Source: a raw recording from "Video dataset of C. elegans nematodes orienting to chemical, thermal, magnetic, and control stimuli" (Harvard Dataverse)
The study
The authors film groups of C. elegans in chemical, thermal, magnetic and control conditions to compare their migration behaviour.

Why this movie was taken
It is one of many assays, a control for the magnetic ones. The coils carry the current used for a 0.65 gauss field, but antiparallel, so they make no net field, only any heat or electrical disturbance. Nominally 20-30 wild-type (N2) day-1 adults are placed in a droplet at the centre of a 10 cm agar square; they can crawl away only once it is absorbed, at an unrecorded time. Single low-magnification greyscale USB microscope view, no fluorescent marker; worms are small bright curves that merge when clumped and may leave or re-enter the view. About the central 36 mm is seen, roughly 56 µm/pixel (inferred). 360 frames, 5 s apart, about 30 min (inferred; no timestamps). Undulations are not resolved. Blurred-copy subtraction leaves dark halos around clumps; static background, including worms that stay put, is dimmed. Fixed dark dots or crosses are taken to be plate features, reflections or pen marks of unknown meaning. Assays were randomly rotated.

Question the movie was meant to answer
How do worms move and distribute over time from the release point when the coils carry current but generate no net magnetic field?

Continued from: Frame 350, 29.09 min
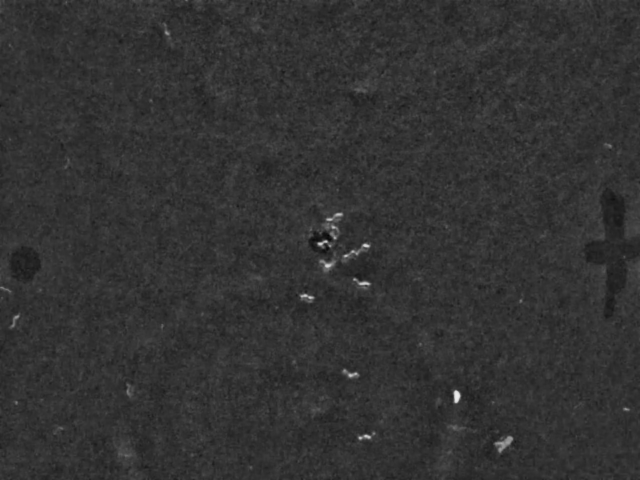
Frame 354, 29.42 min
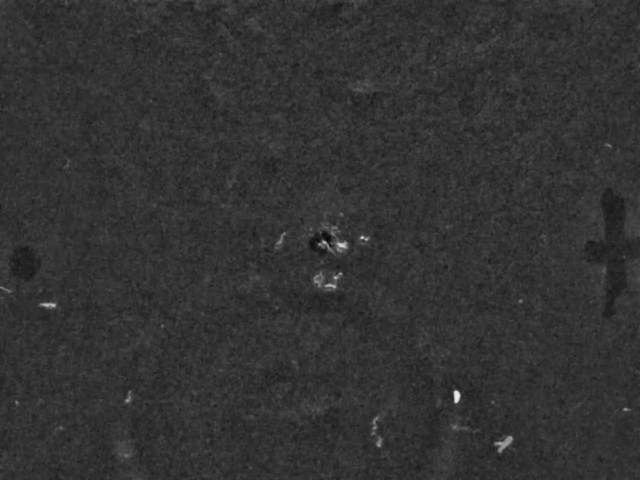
The group keeps exchanging members with the agar around it, and returning worms still slow its net loss. The strand seen at 29.09 min splits by 29.25 min, confirming it was two worms. One then merges with the core's flank; the other turns inward and ends about 2.4 mm out. A different worm curves around the core at roughly 0.14-0.22 mm/s without being pulled in, weakening the idea of a strong liquid hold.

A chain of bodies extends from the core to a worm lingering 3 mm out, then breaks free as a cluster by 29.42 min. Contact or thin liquid bridges may link these bodies briefly, so my earlier reading that such links were weakening was at best partial.

Farther out, a worm runs from about 7.5 to 10.5 mm and lines up with another that has slowed, possibly by chance. One probably leaves the view while another moves inward from about 18 to 16 mm, so headings remain mixed.

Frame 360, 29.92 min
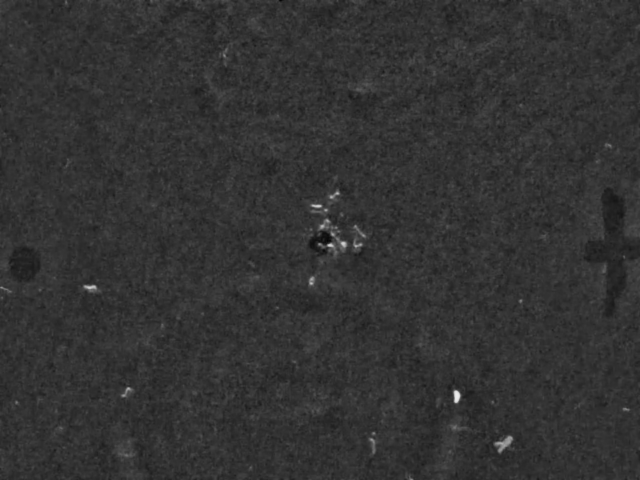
The group is loosening again as the recording ends, yet most visible bodies remain within about 3 mm of the release point. The cluster that broke free at 29.42 min divides within 5 s: one compact worm lingers 2.3 mm out, and a strand alongside the core by 29.67 min is probably a sibling returning. Another worm curves around the core at up to 0.3 mm/s, passing about 2 mm out without merging, so any liquid hold is now weak or confined to the core.

Farther out, one worm crawls steadily inward from about 16 to 13 mm at 0.09 mm/s. A second moves out about 1 mm, then backtracks by 29.84 min, as in a reversal. The aligned pair separates: one runs to the edge of the view at 0.15 mm/s while the other stays near 12 mm, so contact did not hold them. A faint form probably enters from another edge. These opposed paths still show no shared heading; individual search and delayed release explain the slow dispersal best.

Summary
Day-1 adults crawl by passing body bends along muscle, while their nervous system sets turns, reversals and runs. Their spread therefore depends on when they come free and how they steer. For about the first 20 min the group stayed active but hardly dispersed. It opened and tightened around the release point, and excursions to about 3.5 mm ended in return (1.42, 5.00, 11.25 and 14.50 min) with one exception. One worm broke clear at about 8.6 min and ran at roughly 0.27 mm/s out of the view by 9.7 min. A worm, probably the same one, reappeared at that edge and crawled 13-19 mm from the group from 11.83 to 16.67 min. Traction on the agar was therefore normal, so the restraint was probably local, with residual liquid a likely but unseen cause and turning a second one. From about 20.5 min more worms moved out, and from 22.7 min some stayed out, reaching 7.5-11 mm by 24.17 min and 16.5 mm by 25.42 min. They often ran at 0.1-0.3 mm/s, but turning, circling and returns cut their outward gain. The core kept reclosing more weakly, and touching worms separated more readily. At 29.92 min it was open, with most visible bodies still within about 3 mm and a few worms about 12-14 mm out.

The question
The movie answers this partly. Under antiparallel current, all but one of the worms seen leaving stayed near the release point for about 20 min; more then left singly with mixed, changing headings. The frames at 0.00 and 15.00 min show retention, 8.75 min the start of the one early departure, and 24.17, 27.42 and 29.92 min the scattered worms and the remaining core. Movement directions of worms beyond 5 mm after 20 min nearly cancel, so no shared heading is evident. Their positions often lay more on one side, but they come from only a handful of animals, too few to exclude a weak bias. Merged bodies, uncertain identities, worms leaving view, dimming of still animals and the unknown time of droplet absorption prevent a proper count. Two other sham-current plates and one field-cancelled plate also kept a clump at the release point beyond 20 min, so slow release is not peculiar to this plate. None of these is a no-current comparison, so any effect of heat or electrical disturbance stays untested.

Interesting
First, the group repeatedly loosened and tightened before most departures, yet one worm left and ran normally at 8.6 min. This could reflect liquid bridges competing with crawling thrust, or bouts of shared activity. I am confident of the cycling but only moderately of a liquid cause. Varying droplet volume and humidity, filming the meniscus, and comparing paralysed worms would separate these.

Second, free worms turned back or circled on open agar, some about 5 mm from the group. This fits local search after food removal, when reorientations are frequent and then decline (PMC12310198), although attraction to the group or a chemical left by the droplet is possible. The turns are clear; their cause is uncertain. Higher-resolution tracking of single worms, with and without a group or droplet residue, would test it.

Third, several late frames show more free worms on one side, most strongly from 22.5 to 25 min when only a few were out. The early departure went the other way. Unequal release from the group, a plate gradient or chance could produce this. I have low confidence in a real bias. Replicate plates, known rotations, temperature mapping and coils switched off would test it.

